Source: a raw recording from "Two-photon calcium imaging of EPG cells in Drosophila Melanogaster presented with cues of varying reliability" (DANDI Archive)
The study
The authors image EPG (head-direction) neurons in head-fixed Drosophila walking on an air-supported ball, with a visual stripe and/or wind as cues, to ask how cue reliability shapes the head-direction signal and how cues are combined and learned.

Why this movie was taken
It is one of many recordings, not chosen for what it shows. Adult female, fly 30, 60D05/GCaMP7f; GCaMP7f brightens with calcium, a proxy for activity. The protocerebral bridge runs across the frame; each half maps the full circle of directions. A bright stripe rotates in open loop, independent of the fly's turns; its speed, direction and position are not in the file. Top: fluorescence, mean of 12 planes. Bottom: rise above each pixel's 20th percentile; leftover brain movement also shows. 0 to 29.88 s, 138 frames, two volumes averaged per frame (about 0.22 s). Rigid in-plane motion correction, smoothing, fixed contrast; bleaching uncorrected. View rotated 90 degrees, possibly mirrored; scale not recorded. Ball heading (cumulative degrees, separate record): 0 at 0 s, 97 at 4 s, -279 at 10 s, -122 at 15 s, -526 at 23 s, -362 at 27 s.

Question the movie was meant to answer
How is EPG activity distributed along the bridge, and does it change over time while the stripe rotates independently of the fly's turns?

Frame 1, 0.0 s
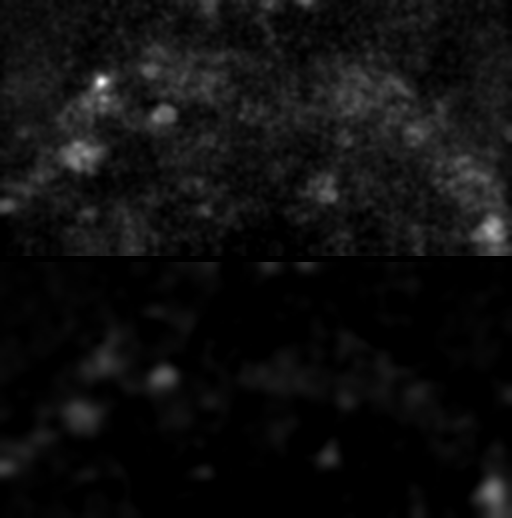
EPG neurons carry the fly's sense of heading. From other work, each EPG neuron takes input in one wedge of the ellipsoid body and sends an axon to one glomerulus of the protocerebral bridge. A single bump of activity on the ring therefore appears as two, one in each half of the bridge. Recurrent excitation and broad inhibition, partly through Delta7 neurons, keep the bump compact. PEN neurons shift it when the fly turns, and ring neurons tie it to visual landmarks [PMC9477501]. Here the stripe rotates regardless of the fly's turns, so self-motion and vision can disagree, and bump movement could show which has more influence.

At the start, GCaMP7f outlines the arched bridge only faintly, with no matched pair of bumps, so I would not assign a heading. The clearest rises are scattered: the outer part of one half, the far outer end of the other, and several compact round spots off the arch that look like cell bodies. A heading bump would not light so many unrelated sites at once, so much of this pattern probably comes from the brain sitting at a slightly different depth at this moment. Only the weak rise along the arch itself is a good candidate for EPG calcium.

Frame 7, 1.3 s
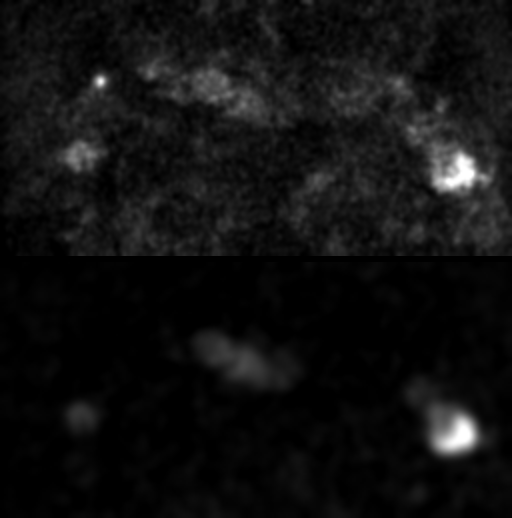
The EPG population condenses its activity into a bump, now readable as a matched pair. After weak, spread-out calcium until about 0.7 s, one outer glomerular region brightens steeply from 0.9 s, while its medial neighbour stays weak. In the other half, a dimmer patch shifts toward the midline. Activity thus moves the same way along the bridge in both halves, inner to outer in one and outer to inner in the other, as expected when one ellipsoid-body bump travels and is copied twice.

Recurrent excitation with Delta7-mediated inhibition probably sharpens the peak. The ball turned only about 12 degrees in the first second, so a strong PEN drive is unlikely, but nothing here reports the stripe. The unequal brightness may reflect differences in expression, depth or cell number rather than in heading.

Several patches present at 0.0 s, including the far outer spot and the off-arch spots, vanish together by 0.2 s, which points to brain movement rather than calcium. A faint outer patch in the dimmer half outlasts them, away from the moving pair, so it is probably not part of the bump.

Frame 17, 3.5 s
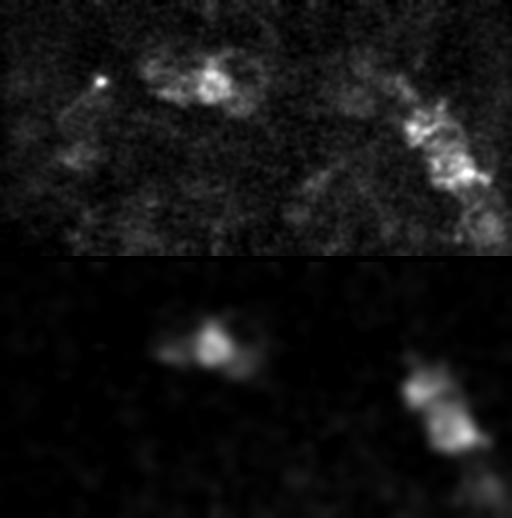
The EPG bump first holds its position, then moves back along the bridge. Until about 2.4 s, calcium stays concentrated in the outer glomerular region of the brighter half, with a weak partner near the midline in the other. From 2.8 s, the medial neighbour in the brighter half switches on while the outer region dims, and the partner bump strengthens and shifts outward. Both copies thus move in the same direction along the bridge, opposite to the earlier shift, supporting one travelling ring bump.

Activity passes between neighbours, with both active at 3.5 s, so the bump probably spans more than one glomerulus, although GCaMP7f's decay may add to the overlap. PEN input is a possible driver, since the ball turned 50 degrees between 2 and 3 s. It turned only about 6 degrees in the next second while the bump kept moving, however, so the stripe could also be pulling it through ring neurons.

The faint outer patch in the dimmer half fades by 2.0 to 2.4 s, so it could have been decaying EPG calcium or brain movement.

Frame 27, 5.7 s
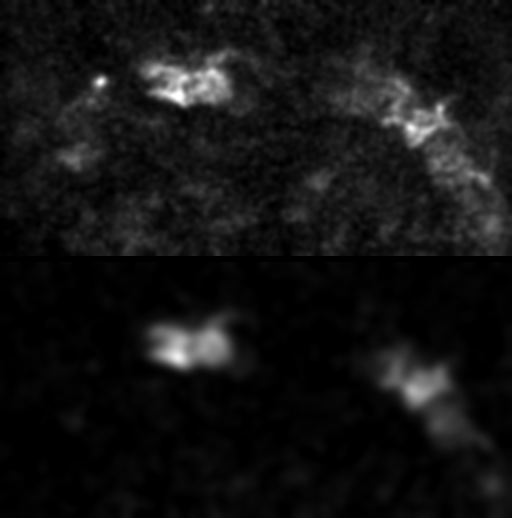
The EPG bump keeps moving in the direction it took from 2.8 s, but with a brief step back. By 3.9 s, calcium in the brighter half fades in the outer glomerular region while the medial neighbour leads, and the partner bump spreads outward. From 4.1 to 4.8 s the outer region rekindles and the partner's activity leans back toward the midline, a slip of roughly 20 degrees on the ring. From 5.0 s the advance resumes, and by 5.7 s a still more medial region has switched on in the brighter half, while the partner's outer portion exceeds its inner one.

Because both halves reverse and resume together, the hesitation probably belongs to the ring's bump rather than to local noise. The ball also reverses here, turning back 38 degrees from 4 to 5 s after 97 degrees the other way. In a closed-loop recording from this fly, where vision and self-motion agree, turns of that sign moved the bump in this backward direction, so PEN drive is a plausible cause of the slip. The ball barely turned from 5 to 6 s, so the renewed advance fits stripe input better.

Neighbours stay co-active and the outer region rises again, so their overlap is not mainly slow GCaMP7f decay. A faint flicker at the partner's outer end near 4.8 s is too brief to read as a second bump.

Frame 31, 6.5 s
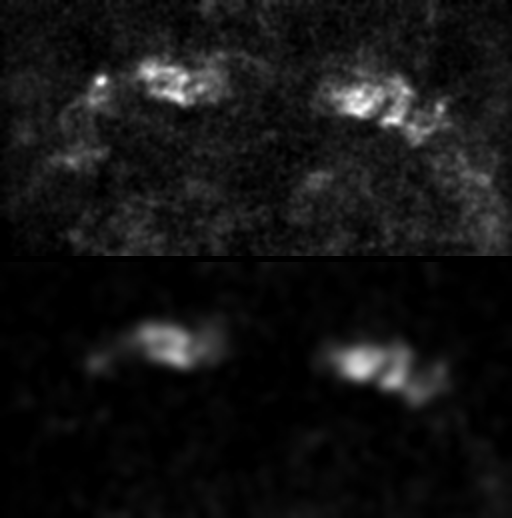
The EPG bump keeps travelling in the direction it has held since 5.0 s, now without a step back. In the half that was brighter earlier, a new medial region switches on at 5.9 s and shares activity with two outer neighbours until 6.3 s. By 6.5 s it leads, while the trailing outer regions fade. In the partner half, calcium drains from the part nearest the midline, and a faint farther-outer patch grows from 6.1 s, so both copies advance together.

The leading edge rises before the trailing edge falls, which fits an asymmetric push followed by inhibition of the wedges left behind. Self-motion does not explain that push well. The ball was nearly still from 5 to 6 s, then began turning in the sense that moved this fly's bump backward in closed loop. Stripe input through ring neurons is therefore the likelier driver.

The two halves now look similarly bright, so a fixed half-wide difference in expression or depth does not explain their earlier inequality.

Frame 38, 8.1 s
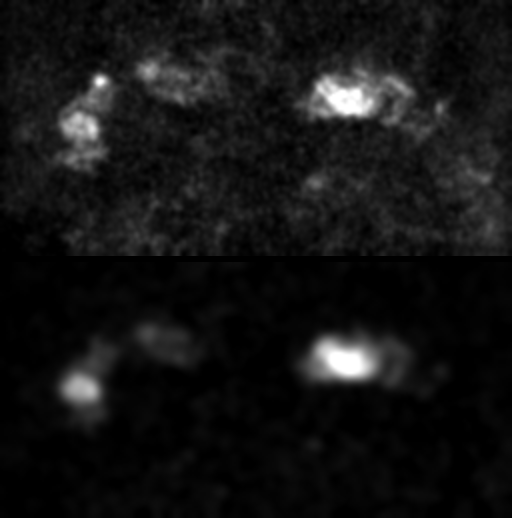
The EPG bump steps back once more, then resumes its advance quickly and sharpens. Up to 6.8 s it edges forward, but by 7.0 to 7.4 s calcium returns to the outer regions of the earlier-brighter half and toward the midline in the partner, a slip of about 35 degrees with weaker peaks over a broader stretch. A faint patch also appears at the partner's far outer end. From 7.6 s the outer regions on one side and the inner region on the other fade. By 8.1 s activity concentrates in a bright medial peak and a new partner peak one region short of the bridge's outer end.

The partner's activity crosses only weakly lit tissue between its old and new sites, so this looks like a quick handover, although weak labelling there could hide a smoother glide. Broad activity giving way to taller, narrower peaks fits recurrent excitation and shared inhibition settling on one heading. The ball turns steadily at about 80 degrees per second through both the slip and the jump, in the sense that moved the bump backward in closed loop. It could therefore help explain the slip but not the jump, which the stripe probably drives.

Renewed inequality between the halves suggests brightness depends partly on which glomeruli are active.

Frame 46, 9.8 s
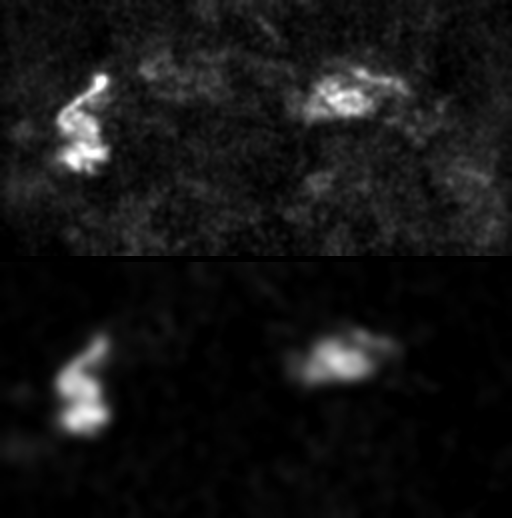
The EPG bump now advances more slowly, in the same direction as its last jump, one neighbour at a time. In the partner half, calcium left near the midline is nearly gone by 8.7 s, while the region at the bridge's outer end rises from then on and overtakes its still-active neighbour by 9.8 s. In the other half, the medial peak loses its trailing outer flank by 8.7 s, then dims and extends faintly toward the midline.

This slow transfer does not look like PEN turning drive. The ball turns fastest just now, 123 degrees from 8 to 9 s and 60 degrees in the next second, in the sense opposite to the bump's travel, while the bump moves only about 10 to 15 degrees per second. Stripe input is probably carrying the bump forward against self-motion input, which may slow it. Recurrent excitation holding the present wedges could do the same.

A thin process leading to the partner's outer regions brightens alongside them, and a similar one appears beside the other peak. These are probably EPG axons filling with calcium, so they should not be read as extra bump width. Part of the weak stretch between the partner's old and new sites is therefore probably axon.

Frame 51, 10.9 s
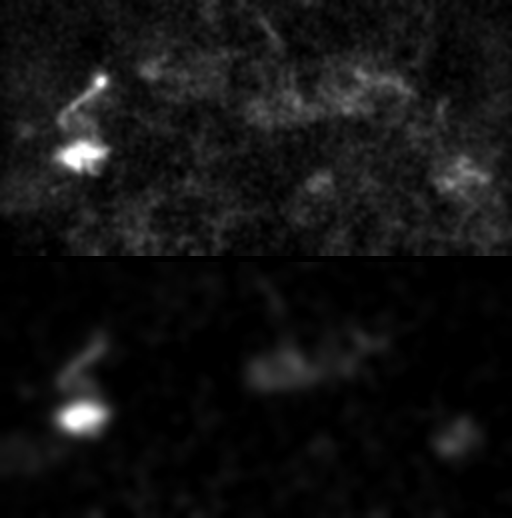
The EPG bump pauses, then moves on in the same direction and appears to reach the seam of the map. Until 10.3 s its copies barely shift. From 10.5 s, calcium in the partner half drains from the inner neighbour and concentrates in the glomerular region at the outer end. In the other half, the medial peak fades and slides toward the midline, while that half's far outer end lights up from 10.7 s. The two ends of one half represent neighbouring directions on the ring, so a bump straddling that join should activate both. Brain movement is a less likely explanation, because the outer rise fits the bump's direction and builds over successive time points.

The single-region peak suggests inhibition sharpening the bump, while splitting it across the seam may partly explain the other half's weakness. The bump advances roughly 40 degrees between 10.3 and 10.9 s, while the ball turns only 10 degrees from 10 to 11 s after its long turn ends. This step is therefore hard to assign to PEN turning drive and fits stripe input better, perhaps released as the opposing turn stops.

The partner's thin process dims as the inner neighbour drains while the outermost region stays bright, so it probably serves mainly that neighbour.

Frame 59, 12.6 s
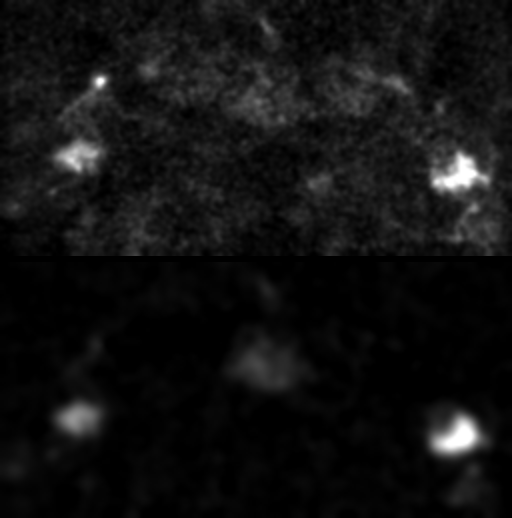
The EPG bump passes through the seam of the map by a gradual crossfade, still in the same direction. In the partner half, the outermost glomerular region stays strong until about 11.6 s and then dims, and its neighbour's axon-like process fades with it. Over the same period the other half's outer region brightens to become the strongest site by 12.4 s. The medial patch loses its outer flank and settles at the midline, probably now including the partner half's innermost glomerulus.

This replacement of each half's old end by its opposite end is what a ring bump copied onto two linear maps should produce, so it strengthens the seam interpretation. The co-active ends are probably flanks of one wide bump rather than competing headings.

The ball reversed at about 10 s and has since turned 40 to 50 degrees the other way, yet the bump keeps the direction it held through the earlier opposite turn. Self-motion cannot have set the bump's direction in both periods, so the stripe is the likelier source. Turning now has the sign that should help the bump along, and its travel is smooth.

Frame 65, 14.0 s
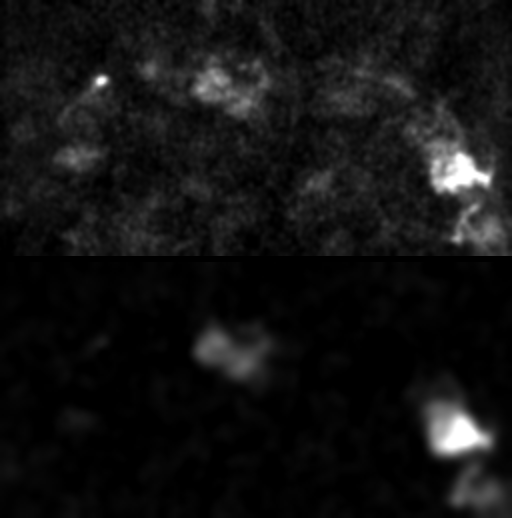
The EPG bump completes its passage through the seam and resumes the arrangement seen at 1.3 to 2.4 s, so it has apparently made about one full circuit of the ring. In the partner half, calcium at the outer end fades almost to baseline by 13.5 s. The midline patch concentrates on that half's side, and a neighbour farther out joins it at 13.7 s, exceeding it by 14.0 s. The other half's outer region stays strongest and spreads toward its medial neighbour, so both copies still move the same way.

The recurring inequality supports a glomerulus-dependent brightness difference. Besides labelling and depth, cell number is a likely cause: in the connectome only two EPG neurons serve each of the two innermost glomeruli on a side, against four in the eighth [PMC9477501]. A curved process and patch beyond the strongest region also brighten; these may be neurites or cell bodies of the active cells rather than bump.

The bump has covered roughly 360 degrees since about 2.4 s, while the ball turned a net 230 degrees or so in the sense that moved it backward in closed loop. The stripe, acting through ring neurons, is therefore the likelier driver.

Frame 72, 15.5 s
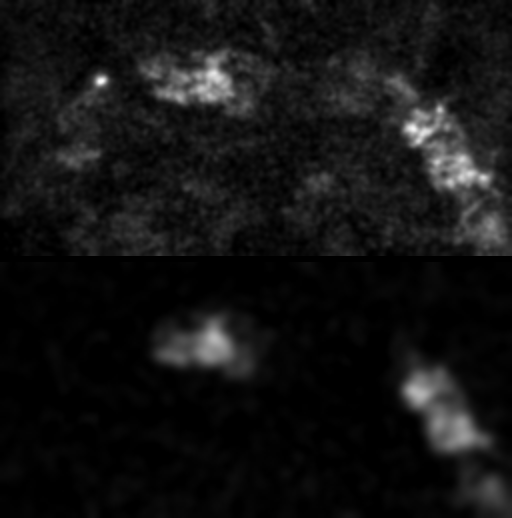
The EPG bump starts a second circuit of the ring, handing activity to the next wedges in the same direction. In the brighter half, the medial neighbour switches on at 14.4 s while the outer region dims, until the two are about equal by 15.3 s. In the partner half, calcium drains from the midline by 15.0 s and a farther-outer neighbour joins from 15.3 s. This repeats the sequence seen around 2.8 to 3.9 s, about 11.5 s later, so the bump's pace has been fairly regular overall.

The lower peak spread over two neighbours probably means the bump lies between wedges, not that its total drive has fallen.

The ball turned a net 157 degrees from 10 to 15 s, opposite to its net turn from 4 to 10 s, yet the bump kept its direction. Self-motion through PEN neurons therefore cannot easily explain both periods, and stripe input through ring neurons becomes the likelier driver.

The curved process fades with the outer region, as expected of its neurites, but the patch beyond persists and may be something else.

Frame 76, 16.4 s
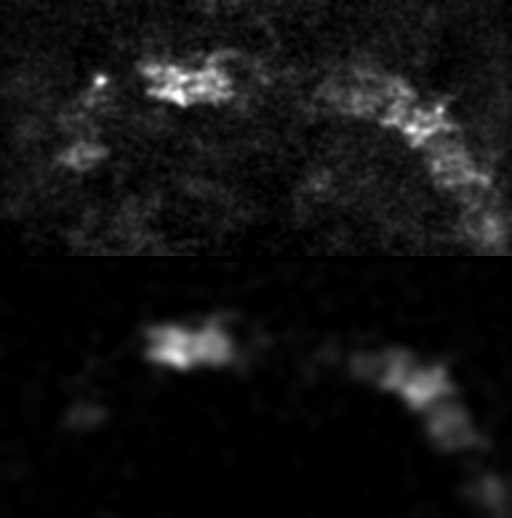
The EPG bump advances to the next wedges without the step back it made at this stage of the first circuit. In the partner half, the outer neighbour gains calcium steadily and overtakes the inner one by 16.1 to 16.4 s, while the flank nearest the midline fades. In the brighter half, the outer region dims, its medial neighbour takes the lead, and still more medial regions join from 16.1 s. This arrangement resembles that near 5.7 s, about 10.6 s earlier, so the second lap is slightly ahead, probably because it lacked that hesitation.

A faint patch also rises at the partner half's outer end from 16.1 s. That end represents directions nearly half a circuit from the present bump, so the patch is unlikely to be a leading flank. It may be a weak, passing second site of activity or slight brain movement, and it is too faint to count as a competing heading.

The ball hardly turned from 15 to 16 s, about 15 degrees, and then began turning faster in the sense opposite to the bump's travel. Self-motion is therefore working against the bump here if it acts at all, so PEN drive does not explain the advance and the stripe remains the likelier pacemaker.

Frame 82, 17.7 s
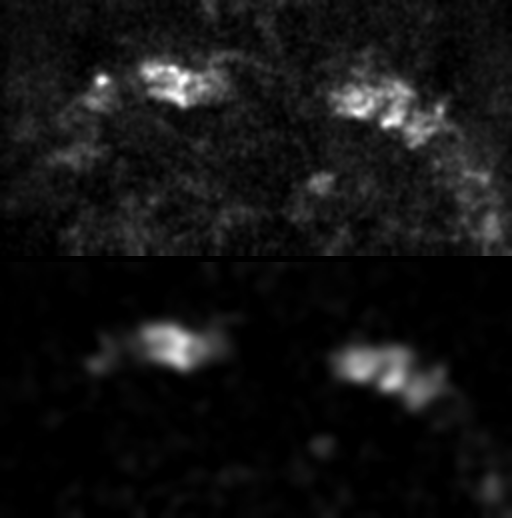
The EPG bump hesitates with a very slight pull back, then advances quickly. Until 17.0 s its main peaks hold, while the medial fringe in the earlier-brighter half weakens a little; the slip is only about 5 degrees on the ring. From 17.2 s, the more medial regions in the brighter half rise steeply and lead by 17.7 s as the trailing outer regions fade. The partner loses its inner region, keeps its outer neighbour and gains a new patch just beyond it, so part of the weak stretch there does hold an active glomerulus.

The first lap also slowed at this stage, at about 5.2 to 5.7 s. Uneven coupling from ring neurons to these wedges could cause that, with recurrent excitation and inhibition holding the bump until the drive overcomes them. The ball turns against the bump's direction at 50 to 60 degrees per second through both the hold and the advance, so a pause in turning does not explain the hold, and self-motion does not explain the advance.

A round spot off the arch brightens with the medial regions. It was among the spots raised by brain movement at 0.0 s, so a slight movement is as likely as calcium in an active cell.

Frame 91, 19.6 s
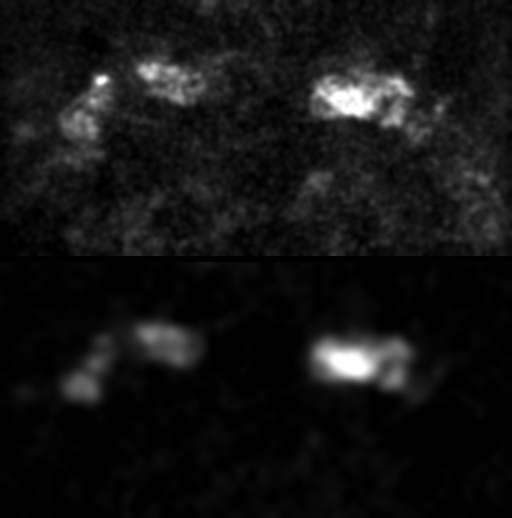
The EPG bump slips back once more before jumping forward. It edges ahead by 18.3 s, but from 18.5 to 19.0 s calcium returns to the trailing outer region of the earlier-brighter half and to the partner's inner flank, while the partner's leading patch weakens slightly. The slip is about 20 degrees. From 19.2 s the advance resumes, and by 19.6 s a medial region in the brighter half dominates as a far-outer partner patch rises and the partner's older peak dims.

Both halves reverse together, so the wobble probably belongs to the ring. It repeats the 7.0 to 8.1 s sequence about 11.5 s later. Uneven ring-neuron coupling at these wedges could explain that, but so could the fly's behaviour, because at both times the ball was turning at about 80 degrees per second in the sense opposite to the bump's travel. Self-motion through PEN neurons may therefore pull the bump back until stripe input wins. Turning continues at the same rate during the jump, so recurrent excitation and inhibition holding the old heading, then releasing it, probably make the final shift abrupt.

The round off-arch spot has faded while the medial peak strengthens, so it does not simply belong to those cells.

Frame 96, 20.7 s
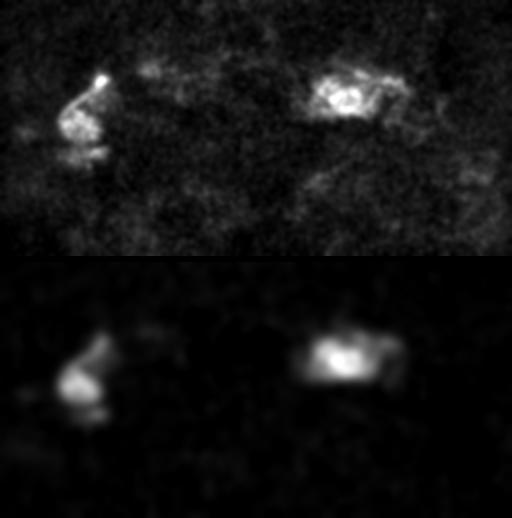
The EPG bump completes its handover and settles on the new wedges, still moving in the same direction. In the partner half, the far-outer glomerular region rises steeply to about 20.1 s and then levels off. The older peak nearer the midline drains more gradually and is nearly gone by 20.7 s. In the other half, the medial region stays dominant while its trailing outer flank fades, and activity spreads faintly toward the midline from 20.3 s. The partner's outermost region joins at about the same time, so the leading edge advances in both copies.

The fast rise and slower loss fit recurrent excitation building the new peak while inhibition silences the old wedges, with GCaMP7f decay probably prolonging their fade. The sequence resembles 8.1 to about 9 s, so the second lap keeps a similar pace, as a steadily rotating stripe could impose. The ball is turning about 80 degrees per second against the bump's direction, so PEN input would slow this advance rather than produce it.

The thin process sharpens as this far-outer region stays active, again supporting an axon. The dim tissue beside it fades, so the earlier gap probably contains both axon and a weakly active glomerulus.

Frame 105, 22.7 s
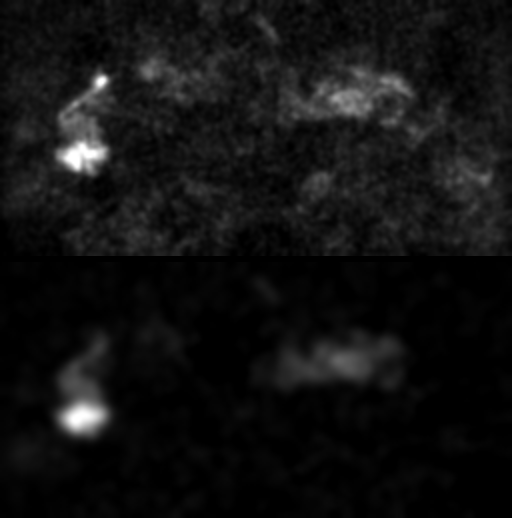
The EPG bump advances to the end of the partner half, but stalls and slips back slightly on the way. The outermost glomerular region there rises fast to about 21.4 s and overtakes its neighbour by 21.6 s. At 22.0 to 22.2 s it dims a little while calcium returns faintly to trailing regions in both halves, a slip of about 10 degrees that leaves the bump well behind its usual pace. The neighbour then drains and calcium concentrates at the end by 22.7 s. In the other half, the medial peak dims and spreads toward the midline, so the copies move on together. That half's far outer end shows little rise above baseline, so the seam crossing is not yet clear.

Reaching the end matches the 9.8 to 10.9 s sequence about 11.8 s later. The ball turned only 7 degrees from 21 to 22 s, so a fast turn does not explain this slip; recurrent excitation holding the old wedges, or a slower stripe, could. From 15 to 23 s the bump covers roughly 215 degrees while the ball turns a net 404 degrees the opposite way, which favours stripe input through ring neurons over PEN drive as the pacemaker.

The thin process loses calcium with the neighbour as the outermost region peaks, again suggesting that it serves mainly that neighbour.

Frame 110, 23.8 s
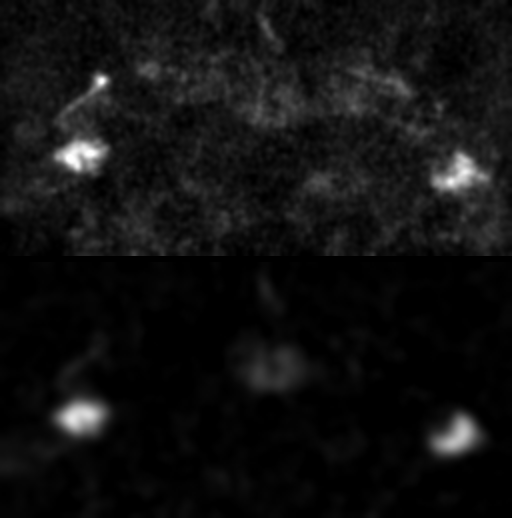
The EPG bump now crosses the seam of the map for the second time, still in the same direction. In the brighter half, the medial peak loses calcium from its outer flank inward until a dim patch remains around the midline by 23.8 s. That half's far outer glomerular region flickers faintly at 22.9 s, falls back near baseline to 23.3 s, then rises steeply and nearly matches the partner's outermost region. The latter remains strong as its inner neighbour and the thin process fade.

The sustained rise comes only after much of the medial activity has drained, and about 13 s after its counterpart in the first lap, where the handover was more gradual. The bump had already fallen behind in the stall at about 22 s, and it catches up by roughly 50 degrees between 23.3 and 24.0 s. Recurrent excitation and shared inhibition probably held it at the seam until continued drive recruited the next wedges abruptly. A slower stripe could also explain the delay. The ball is almost still, turning about 14 degrees from 23 to 24 s as it reverses, so PEN drive is unlikely to have produced this catch-up.

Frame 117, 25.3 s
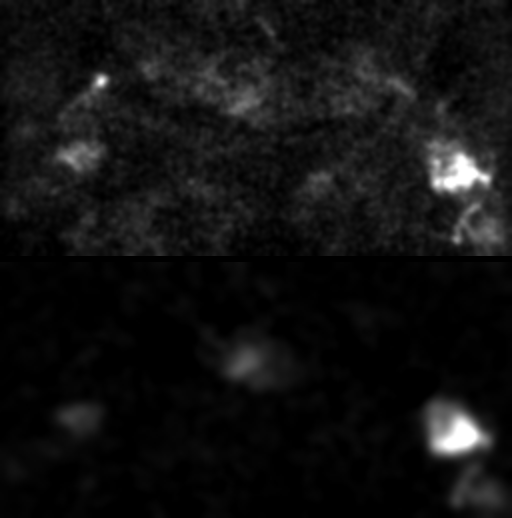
The EPG bump completes its second seam crossing and keeps its direction. In the partner half, the outermost glomerular region dims from about 24.2 s and is only slightly above baseline by 25.3 s. The other half's outer region becomes the strongest site by 24.2 to 24.4 s, then spreads toward its medial neighbour. The midline patch, broad at first, condenses on the partner's side by 24.9 s, so both copies advance together.

The new outer region took the lead about 12 s after it did in the first lap, so most of the late start was recovered by a quicker handover. This fits recurrent excitation holding the old heading, then rapid recruitment with shared inhibition suppressing the old wedges. The ball reversed at about 23 s and now turns roughly 50 degrees per second in the sense that moved the bump forward in closed loop. PEN drive could therefore be helping here. The stronger argument for the stripe is that the bump held the same direction through the earlier opposite turn.

The curved process and the patch beyond it brighten again with this outer region, so both are probably linked to its active neurons.

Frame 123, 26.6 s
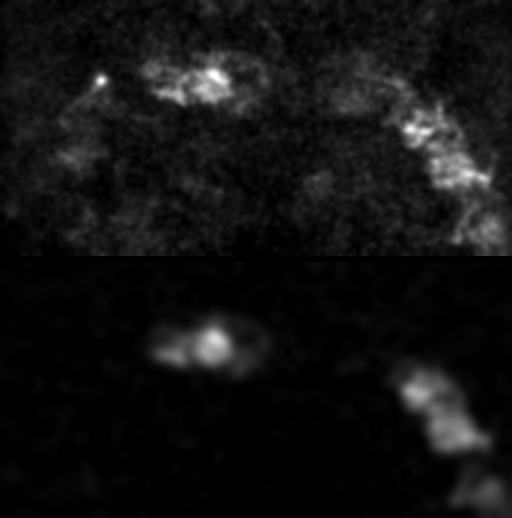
The EPG bump begins a third circuit of the ring, again passing to the next wedges without turning back. The strong outer region of the brighter half holds until about 26.0 s, when its medial neighbour switches on. By 26.6 s the neighbour slightly leads as the outer region dims. In the partner half, calcium at the outer end is nearly gone by 26.0 s, while the midline patch strengthens and shifts outward, and a farther-outer neighbour joins clearly only at 26.6 s.

The medial neighbour reached half its peak at about 2.9, 14.3 and 26.3 s, intervals of 11.4 and 12.0 s. Over each of those laps the bump gained 360 degrees while the ball turned a net 240 degrees the opposite way. The similar ball totals mean that equal lap times alone do not rule out self-motion. The sign does weigh against it, and so does the bump's steady direction through ball turns of both signs within each lap. The stripe therefore probably paces the bump through ring neurons.

The patch beyond the outer region stays bright as that region dims. It lags the bump instead of leading it, so it is not the next glomerulus; slow calcium in cell bodies or neurites of those neurons is possible.

